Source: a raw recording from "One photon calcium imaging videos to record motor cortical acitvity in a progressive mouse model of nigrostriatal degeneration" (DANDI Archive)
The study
The authors image primary motor cortex (M1) repeatedly in MitoPark mice, which progressively lose nigrostriatal dopamine neurons, and in control mice at several ages, during a reach-to-grasp task.

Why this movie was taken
It is one of many recordings in a longitudinal collection, not chosen for its content, and may be uneventful. It shows MitoPark mouse ncb2769 at the 14-week age point, freely moving. Excitatory neurons express GCaMP6f (CaMKII promoter, AAV), brighter as calcium rises; the cells are listed as layer 5 corticospinal. M1 is viewed from the side through a prism lens with a head-mounted one-photon microscope at 20 Hz. Left: fluorescence with out-of-focus glow; any vessels look dark. Right: local change from baseline (dF/F minus a 25 px blur, zeroed at each pixel's 25th percentile; black -0.5%, white +5.9%); active neurons appear as bright spots, but vessel edges can also show with motion or width changes. The clip runs 0 to 59.45 s (171 frames, each averaging 7 raw frames, about 0.35 s), excerpted from late in the session. Field-wide changes are removed on the right. No motion or bleaching correction was applied here. Reach times and scale are not given; orientation may be rotated or mirrored.

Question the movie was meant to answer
How does M1 neural activity, alongside skilled movement, compare across ages and with controls as striatal dopamine declines?

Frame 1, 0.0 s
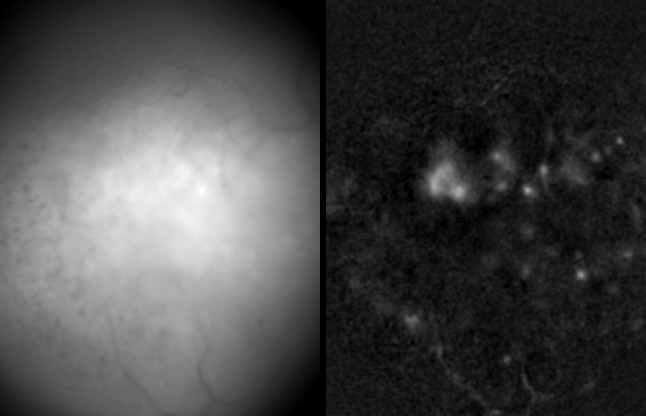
Layer 5 corticospinal neurons in M1 are the excitatory cells that carry motor commands to the spinal cord, and here a sparse subset is already active. When these cells fire, calcium enters through voltage-gated channels and binds GCaMP6f; each transient outlasts its spikes, so brightness reports recent firing rather than single spikes. Dopamine shapes this output indirectly, through striatum, basal ganglia and thalamus, and also through sparse dopaminergic fibres in M1 itself. MitoPark mice lose nigrostriatal neurons gradually because their dopamine neurons lack the mitochondrial factor Tfam, and at 14 weeks that loss is probably under way but incomplete. The study asks how activity during reaching changes as dopamine falls; a single clip can show only one animal's pattern.

At this moment about a dozen compact, soma-sized spots exceed their own baselines, most of them in a band across the middle of the tissue, with a few scattered below. The largest signal, a broad patch with a brighter spot at its edge, is probably several neighbouring cells or out-of-focus cells and dendrites active together. Most of the labelled tissue is quiet or below detection. The thin branching lines follow dark vessels in the raw view, so they reflect vessel movement or width changes, not firing. Whether the mouse is reaching is unknown.

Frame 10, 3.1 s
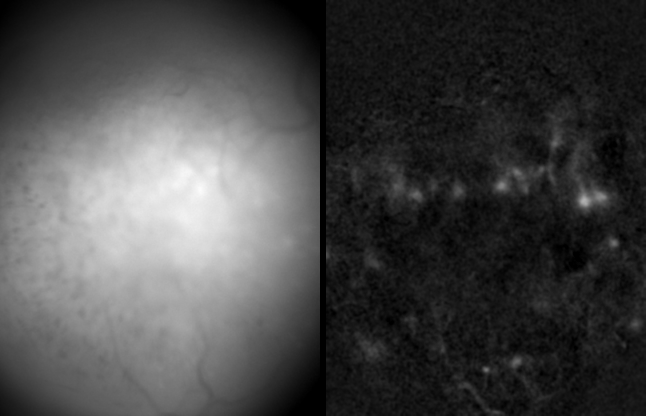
The active set of corticospinal neurons has turned over within three seconds, so firing passes among different cells, mostly within the band, rather than the band switching on as a whole. The large patch that dominated at the start fades over about 1.4 s, leaving small, separate spots by 2.1 s. This fits the earlier guess of several neighbouring cells plus out-of-focus signal. Two scattered cells below the band also dim over one to two seconds.

As these decline, a cluster farther along the band brightens by 2.1 s. In the same second a lone cell below the band flashes to become the strongest compact signal, then dims by 3.1 s. A pair in the band above it goes from faint to the strongest signal between 2.8 and 3.1 s. The quick rise fits calcium entering during a short burst; the slower declines probably combine tapering firing with calcium clearance and GCaMP6f unbinding. A changing motor command could recruit cells this way, but no behaviour is visible to test it. One streak above the band follows a vessel; another, above the bright pair, could be dendrite or motion.

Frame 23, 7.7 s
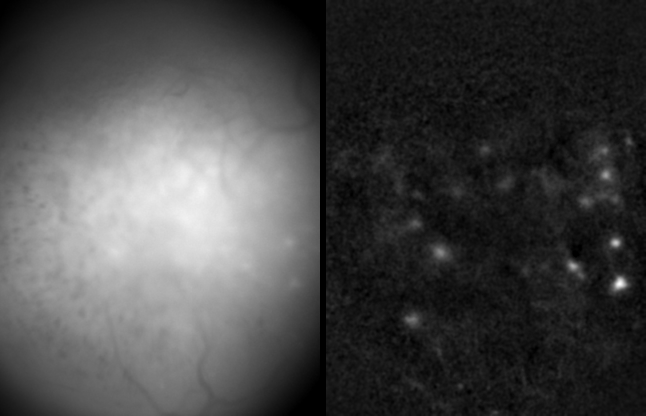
Corticospinal firing has moved out of the band: its cells fall nearly quiet while scattered neurons, mostly below it, take over one by one. The bright pair stays strong until about 4.5 s, then declines over roughly three seconds. Two thin processes rise from the pair, are clearest near 3.5 s and are gone by about 4.5 s, while the cell bodies are still bright. Thin apical dendrites clear calcium faster than cell bodies, so brief dendritic filling would explain this; the upper part of the streak runs close to a vessel, so motion may add to it there.

The single cell below the pair fires again by 4.5 s and stays high until 7.0 s. GCaMP6f usually decays within a fraction of a second to about a second after brief firing, so this plateau probably reflects repeated spiking. Its lower neighbour appears by 5.9 s and is the strongest by 7.7 s, while others brighten below and above the band. This staggered recruitment weakens the idea that turnover stays within the band. It could accompany a changing movement or posture, but the mouse's behaviour is unseen.

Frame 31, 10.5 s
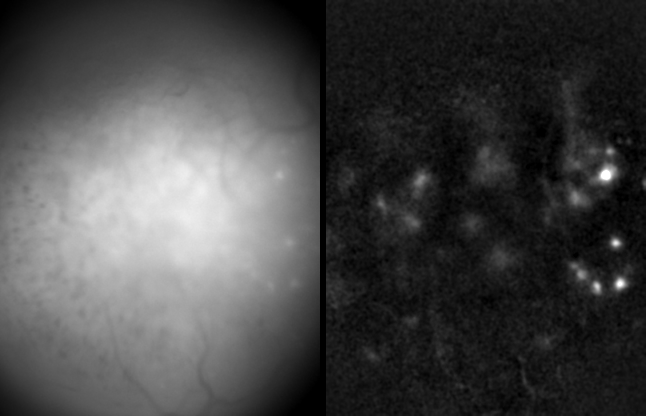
Corticospinal recruitment now combines sustained firing with a second, broader wave. The cell that was strongest at 7.7 s and its neighbour just above stay bright throughout. That is too long for a single brief burst, so they probably keep spiking. In contrast, the scattered cells away from this group fade over about two seconds.

Higher in the same group, one neuron brightens at 8.0 s, weakens by 9.1 to 9.4 s, then becomes the strongest signal by 10.1 s, which suggests a pause and a stronger second burst. A new cell joins beside the sustained pair, faint at 9.4 s and clear by 10.1 s. From 9.1 s the quiet middle band also reactivates, first as a few spots, then as hazier patches that are probably deeper cells or dendrites. Firing therefore returns to the band rather than leaving it for good.

Shared input at a movement change, perhaps from thalamus or other cortex, could explain the near-coincident rise around 10 s, but behaviour is unseen. A thin line there follows a vessel; the broader streak above could be dendrite.

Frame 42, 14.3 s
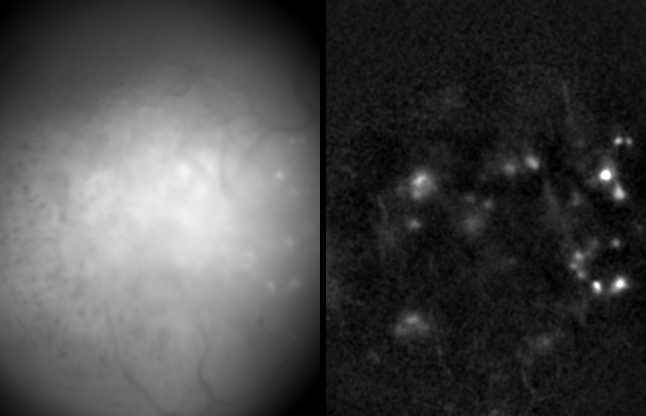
The wave of corticospinal firing that began near 10 s breaks up into staggered local activity while a core of cells keeps firing. The hazy mid-band patch and a cell beside the brightest neuron both peak near 11.2 s. The patch is largely gone by 12.9 s and the cell fades more slowly. Meanwhile the far-end cluster of the band brightens by 12.6 s and holds, and a patch below it builds more gradually.

The brightest neuron stays active throughout, so repeated spiking is more likely than slow GCaMP6f decay. In the arc of cells below it, the lead passes from one member at 11.2 to 11.9 s to its neighbours, while another dims steadily. Such opposite changes between adjacent cells argue against a shift in focus and suggest partly separate synaptic drive. By 14.3 s, compact cells in the band and beside the brightest neuron have joined. This could reflect successive phases of a movement, but that remains a guess.

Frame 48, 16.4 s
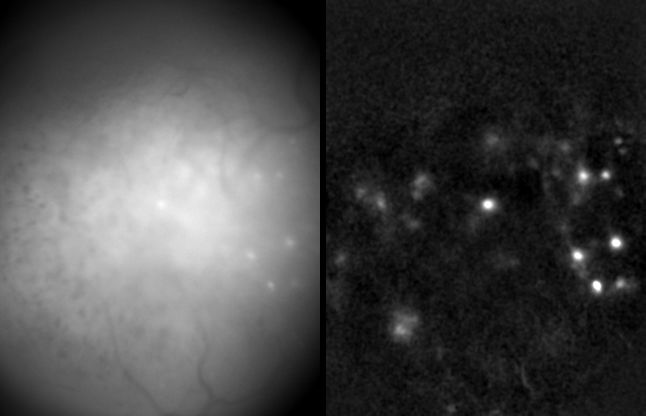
Corticospinal firing is handed to a new set of cells, while at least one neuron in the arc stays bright throughout. The cell that had led since about 10 s dims after 15.0 s, its lower neighbour fades, and a cell on its other side rises from haze at 15.4 s to overtake it by 16.4 s. In the arc, one member weakens as the cell above it and another member strengthen.

In mid-band, a single neuron climbs from barely detectable at 14.3 s to a strong signal by 15.4 s and holds there. It also stands out in the raw view, so it is not a product of background subtraction. GCaMP6f responds to a brief burst in well under a second, so this ramp and plateau suggest accumulating spikes. The band's other pair fades meanwhile, again pointing to partly separate drive.

The streak leading to the arc peaks near 15.0 to 15.7 s; its upper part lies near a vessel, so dendrite and vessel motion both remain possible.

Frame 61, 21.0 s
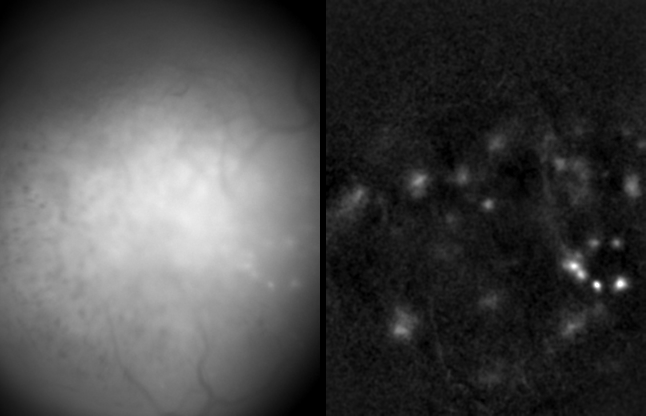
Corticospinal firing changes hands again, and the arc recruits close neighbours as its earlier leaders fade. The mid-band neuron declines over about three seconds from 17.8 s, too slowly for GCaMP6f decay alone, so its spiking probably tapers. The pair above the arc also gives way to a diffuse patch, probably deeper cells or dendrites.

Within the arc, a new cell appears by 18.9 s. By 19.6 s the lower neighbour of a former leader has overtaken it, and another cell beside it strengthens by 20.3 s. The lowest cell stays the brightest of the arc until about 20.3 s, then weakens, as the one next to it climbs steadily to become one of the strongest.

Vessels gain paired bright and dark edges at 18.9 s, so the tissue shifted, perhaps with a body movement. The newly active arc cells stay bright as those edges fade, favouring real calcium signals. The upper part of the streak above the arc is now better explained as vessel motion; its lower end could still be dendrite.

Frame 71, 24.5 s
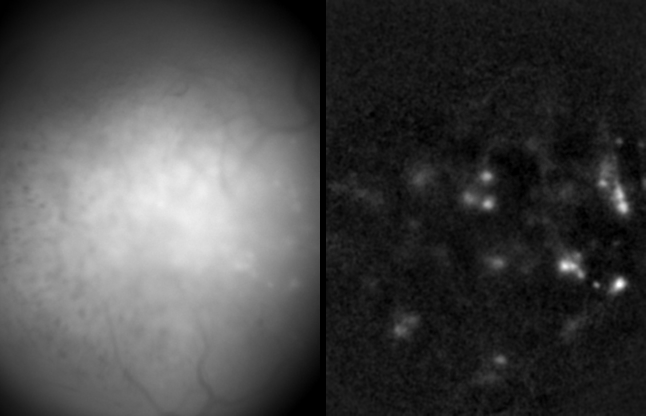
Corticospinal firing thins to a few persistent cells, then recruits new local groups. In the arc, the lowest cell weakens further while its neighbour and the cells on the arc's inner side stay active, and the two small cells above fade by about 23 s. The far-end band cells also decline, so this lull is broad but not uniform.

Against it, the mid-band neuron that was bright from about 15 to 18 s fires again: having faded to near baseline by 21.7 s, it brightens from 22.0 s and holds through 23.8 s, long enough to suggest repeated spiking. As it eases, two close neighbours become clear by 24.5 s, again showing staggered rather than synchronous recruitment. Above the arc, a spot with a thin tail appears at 23.8 s and becomes a chain of bright spots by 24.5 s. Several neighbouring cells are likely, perhaps with dendrite between them.

Vessel edges stand out from 21.7 s, reverse as the tissue jumps near 22.8 s, are strongest at 23.1 s and have mostly gone by 23.5 s. Tissue movement therefore exaggerates the brief dip of the arc at that moment. The new groups are clearest after this subsides, favouring calcium signals; a link to a movement remains a guess.

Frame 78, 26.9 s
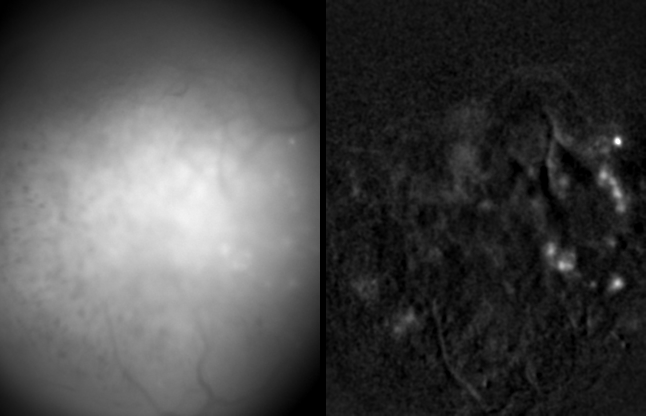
Corticospinal activity drains from the mid-band while the group above the arc keeps firing and shifts its lead along the chain. The mid-band trio fades over about two seconds and the lone cell low in the tissue also goes quiet. A broad haze beside the trio appears by 25.9 s and thins within a second, probably deeper cells or neuropil briefly active together.

In the chain, the lower end leads at first, but its upper member is stronger by 26.6 s. This separate timing supports several cells rather than one dendrite. Just above, a compact neuron brightens by 25.2 s, dips at 25.9 s and returns stronger by 26.6 s, which suggests two bursts; it also stands out in the raw view.

The arc's persistent cells stay active, though weaker. Their upper neighbour appears at 25.2 s, fades, then brightens again at 26.9 s. Vessel edges sharpen in that same frame, so tissue movement may exaggerate this last rise.

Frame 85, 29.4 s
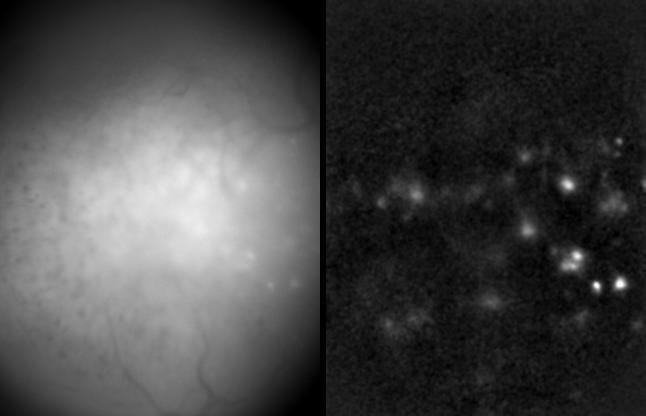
A broad wave of corticospinal firing re-enters the band while the chain above the arc gives up its lead. From 27.3 to 28.0 s, cells along almost the whole band brighten within about 0.7 s. That is close enough to suggest shared excitatory drive, though membership soon diverges: mid-band cells fade while the far-end cluster stays active and shifts its lead between neighbours. One neuron just across the vessel from mid-band climbs from faint at 27.6 s to very bright by 28.7 s and holds, probably through repeated spiking.

The arc also changes leaders. Its innermost cell fades after 27.6 s as the neighbour that led near 16 s takes over by 29.0 s. The arc's lowest cell, bright from about 12 to 21 s and then faint, also fires again from 27.6 s beside its persistently active neighbour. Another neuron, on the band side of the arc, appears only at 29.4 s.

Vessel edges fade as this wave builds, so motion does not explain it. They had peaked at 26.9 s, just before, but similar shifts near 18.9 and 23.1 s brought no clear net rise in active tissue. A link with body movement is therefore weak, and motion may also hide faint cells.

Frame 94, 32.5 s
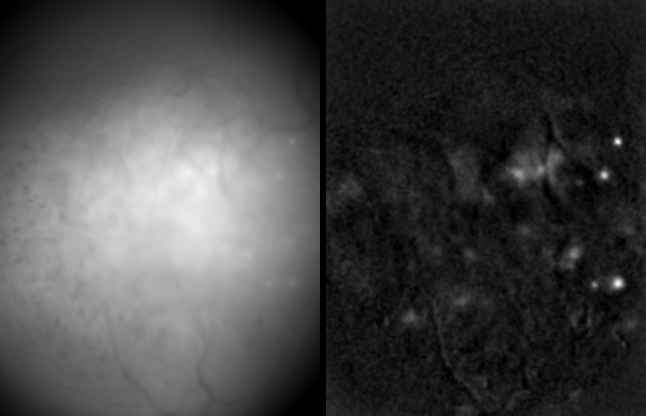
The broad wave of corticospinal firing collapses, leaving a smaller set of active cells near the edge of the field and a new local patch. The far-end cluster loses most of its signal by 30.4 s. The bright compact neuron beside the vessel falls sharply over the same second, whereas the one that appeared last, on the band side of the arc, fades over about three, so its firing probably tapers.

Against this decline, the outer neuron that had led from about 10 to 15 s fires again: it is clear by 30.4 s, peaks near 31.2 s and then eases, while the cell above it brightens and stays high. Both are visible in the raw view. In the arc, the persistently active neighbour of the lowest cell remains strong while the lowest cell itself and the pair above weaken, again suggesting separate drive.

A mid-band patch builds by 30.8 s, probably from several cells or neuropil, before vessel edges strengthen at 31.5 s. Its early growth therefore need not follow a tissue shift, but motion may exaggerate its brighter spots at 32.5 s and the broad haze beside it.

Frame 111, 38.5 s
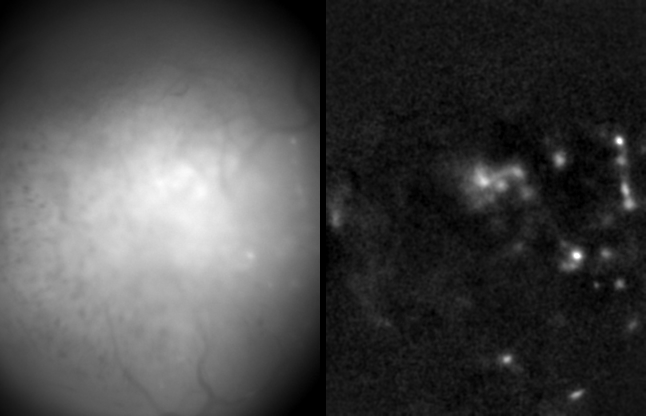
Corticospinal firing persists in one arc neuron while the groups around it turn over, and a second recruitment ends the interval. The arc neuron that took over near 29 s climbs again by 33.6 s and stays the brightest until at least 37.4 s, easing slightly by 38.5 s. It also stands out in the raw view, so repeated spiking is likely. The arc's lowest cell strengthens again at 34.6 s and then fades, while the outer pair weakens.

After the vessel edges fade, the mid-band resolves into separate spots, so at least part of the earlier patch was real activity. Its lead moves to a broader cluster, and a curved trail of cells or neuropil toward the arc peaks around 35.7 s and dims.

Between 37.4 and 38.5 s, the cluster rebounds as the upper outer neuron strengthens and a beaded line lights up beneath it, giving the widest active area so far. Neighbouring cells or a calcium-filled dendrite could form that line; with vessel edges faint, motion is less likely. Shared input could explain the coincidence, but behaviour is unseen.

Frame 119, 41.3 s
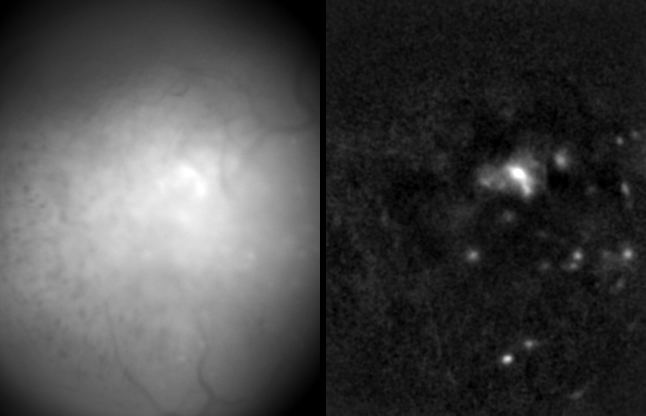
Corticospinal firing passes through a quick relay: one strong burst, a scattered wave, then renewed drive within the mid-band cluster. The compact neuron between that cluster and the beaded line, already moderately active, flares between 38.8 and 39.5 s, then falls back near its earlier level by 40.9 s. This fast rise and fall fits a short burst on top of lower firing followed by GCaMP6f decay, unlike the long plateaus seen elsewhere.

As it flares, the arc's leader dims and an outer arc cell appears and holds. Several isolated cells between cluster and arc brighten at staggered times, while the low neuron peaks around 40 s and a neighbour joins it.

The beaded line fades unevenly, its lower end going first while a middle bead lingers, which favours separate cells over one dendrite. The cluster's earlier leading side weakens by 39.9 s. Its opposite side then builds to the strongest signal at 41.3 s and is obvious in the raw view; several overlapping cells probably contribute. Vessel edges stay faint, so motion is an unlikely cause.

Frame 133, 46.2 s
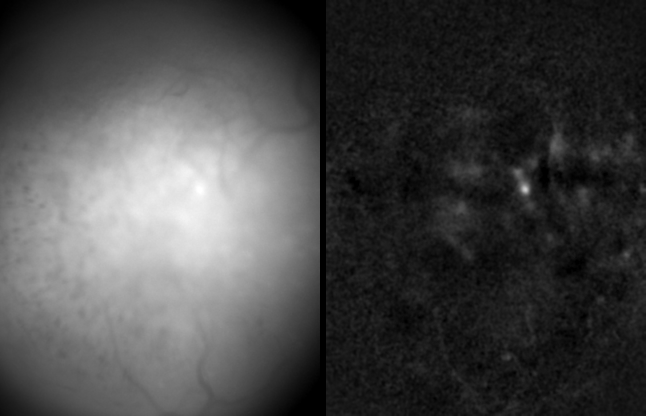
Corticospinal activity drains into one of the deepest lulls so far, with a closely spaced mid-band pair the last cells clearly active. The cluster peaks near 42.0 s, then resolves by 43.0 s into two compact spots with weaker neighbours, supporting the earlier view that several overlapping cells contributed. The lead passes from the upper to the lower spot by about 44 s, and both dim over about three seconds. That is too slow for GCaMP6f decay after one burst, so their spiking probably tapers. The lower one still stands out in the raw view at 46.2 s.

The neuron across the vessel that flared near 39.5 s fires again, with a few outer cells, between 42.0 and 42.7 s. Vessel edges are strongest later, from 43.0 to 44.1 s, so tissue movement does not readily explain the start of this second burst, though it may alter its decline. The scattered cells below and the low neuron fade in stages. The lull persists at 45.5 s, when most vessel edges have softened, so motion alone is unlikely to explain it; reduced shared excitation is possible. The hazes at 46.2 s could be neuropil or a focus shift.

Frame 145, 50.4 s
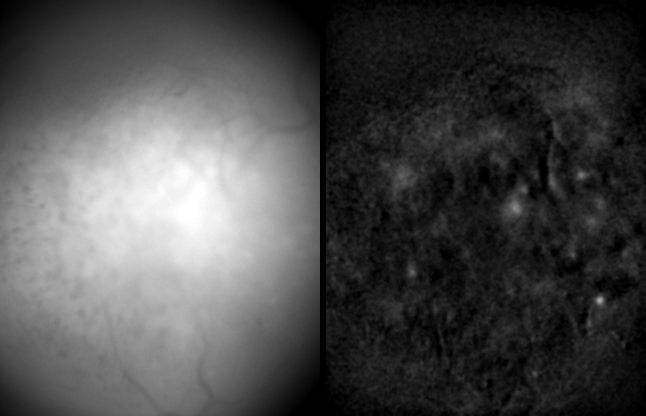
Corticospinal firing stays sparse and passes between single cells, extending the lull rather than ending it in a broad wave. The mid-band pair weakens unevenly: its lower member is still detectable at 49.7 s, so tapering spiking remains likely. The hazes beside it strengthen by 46.9 s and mostly thin by 48.3 s, as expected for brief neuropil or deeper-cell activity.

An outer neuron rises by 47.6 s and fades by 49.7 s, while a cell low in the tissue is active from about 46.9 to 49.0 s. Another compact neuron, between these two, is faint at 48.3 s, strong by 49.0 s and still bright at 50.4 s. It probably keeps spiking, and its rise precedes the strong vessel edges of 49.7 to 50.4 s.

Those edges indicate tissue movement or vessel-width change. The raw fluorescence meanwhile rises about 5% across the field, even at the dim margin where no cells are resolved. Light, focus or blood volume is therefore a likelier cause than firing, and a fully shared neural signal would be hidden in the local view. A broader patch just below the old pair appears only at 50.4 s; several cells may be starting to fire there, but motion or a focus shift could contribute.

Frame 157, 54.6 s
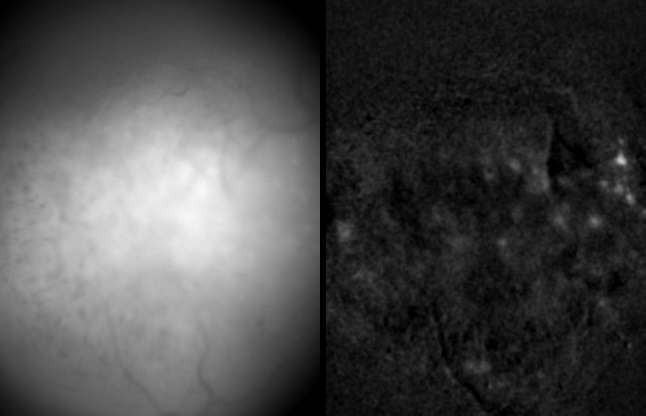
A new wave of corticospinal firing ends the lull, then narrows to cells near the outer edge. The patch below the old pair persists at 51.1 s, when vessel edges have weakened, so at least part of it was real activity. At the same time the far-end band flares briefly and several mid-band and outer cells light up, which suggests shared excitatory drive. The arc that led for much of the first 40 s takes no part, so the drive is selective.

The wave then sorts into individual cells. By 52.5 s a row of compact neurons runs along the band, across the vessel, to the outer group. One mid-band member leads at 53.2 s while its neighbours dim and the outer group strengthens. A cell between the row and the silent arc brightens only at 53.9 s. The low compact neuron fades over several seconds, so its spiking probably tapers.

By 54.6 s the row is weak and a different outer cell leads. A strong vessel edge and darkened tissue beside it suggest movement or vessel widening, which may hide some remaining activity. The wave began around an earlier tissue shift, but behaviour is unseen.

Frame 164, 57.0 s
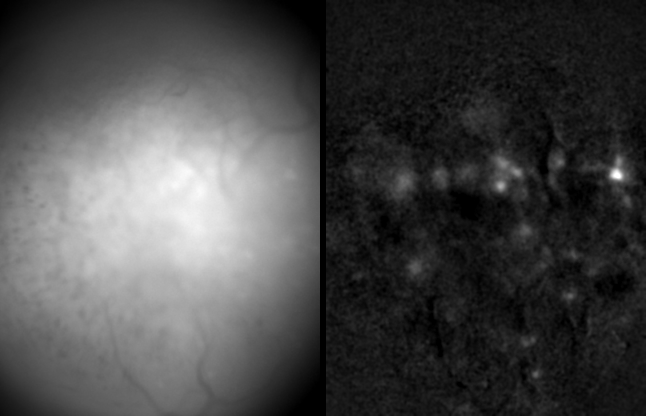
Corticospinal firing shifts from the outer edge back into the band, then restarts at the edge through a different neuron. When the strong vessel edge softens at 54.9 s, the outer group stays bright and the row beneath does not rebound, so its decline was probably real rather than hidden by movement.

From 55.3 to 56.0 s the outer group weakens while patches on the far-end side of mid-band and a compact mid-band neuron brighten together, suggesting shared excitatory drive. Their later course differs: the patches ease, the compact neuron stays active, and its lower neighbour rises from about 56.7 s to match or exceed it by 57.0 s.

The outer neuron just below the former leader flares in the same 0.3 s and stands out in the raw view, fitting a burst. Scattered low cells also appear, one from 56.7 s. Vessel edges sharpen again from 56.0 s, so movement may alter some of these signals, but the band patches began beforehand.

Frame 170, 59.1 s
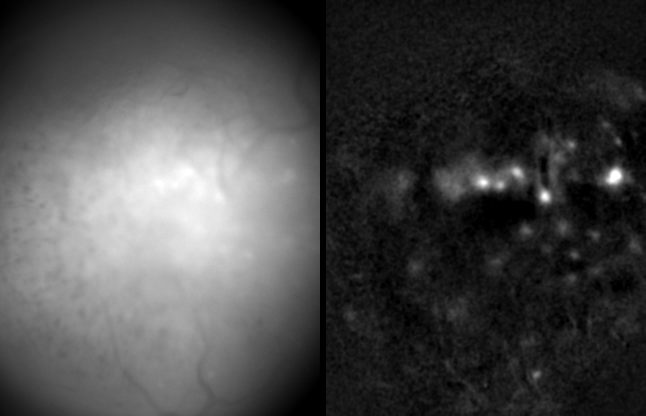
Corticospinal firing ends the clip with another rapid recruitment in mid-band, while the outer neuron that flared near 57.0 s stays bright throughout, so it probably keeps spiking. Mid-band's upper neuron fades by 57.7 s, but its lower neighbour holds its signal for over a second. Several cells below the band brighten between 57.4 and 57.7 s, then mostly dim over the next 1.5 s, suggesting a brief, scattered wave.

A haze builds on the far-end side of mid-band by 58.4 s, probably from deeper cells or neuropil. A compact neuron emerges at its edge by 58.8 s. By 59.1 s that neuron, another mid-band cell and one beside the vessel are all strong and stand out in the raw view. Their near-coincident rise suggests shared excitation after local activity had built up. The elongated signal beside the vessel more likely reflects movement or width change, which may exaggerate the adjacent cell's rise. Without reach times, the link to movement stays open.

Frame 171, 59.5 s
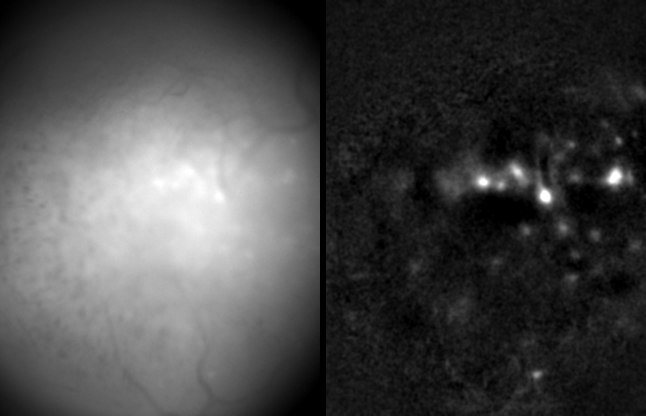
Corticospinal recruitment in mid-band is still growing as the clip ends, now concentrated in a few cells. The neuron beside the vessel brightens further to become one of the strongest signals and is clearer in the raw view. The elongated vessel signal weakens over the same 0.35 s, so the earlier concern that movement exaggerated this cell's rise now looks less likely, and continued spiking fits better. A thin process above it could be an apical dendrite, but it runs along the vessel edge.

The compact neuron at the edge of the haze and the upper mid-band cell also strengthen, while the haze thins and the small cell between them does not gain. Drive is therefore shared but unequal. The outer neuron stays bright, consistent with sustained firing.

Over the minute, small groups repeatedly took turns, with occasional broader waves and lulls. Whether dopamine loss shapes this pattern needs reach times, other ages and controls.

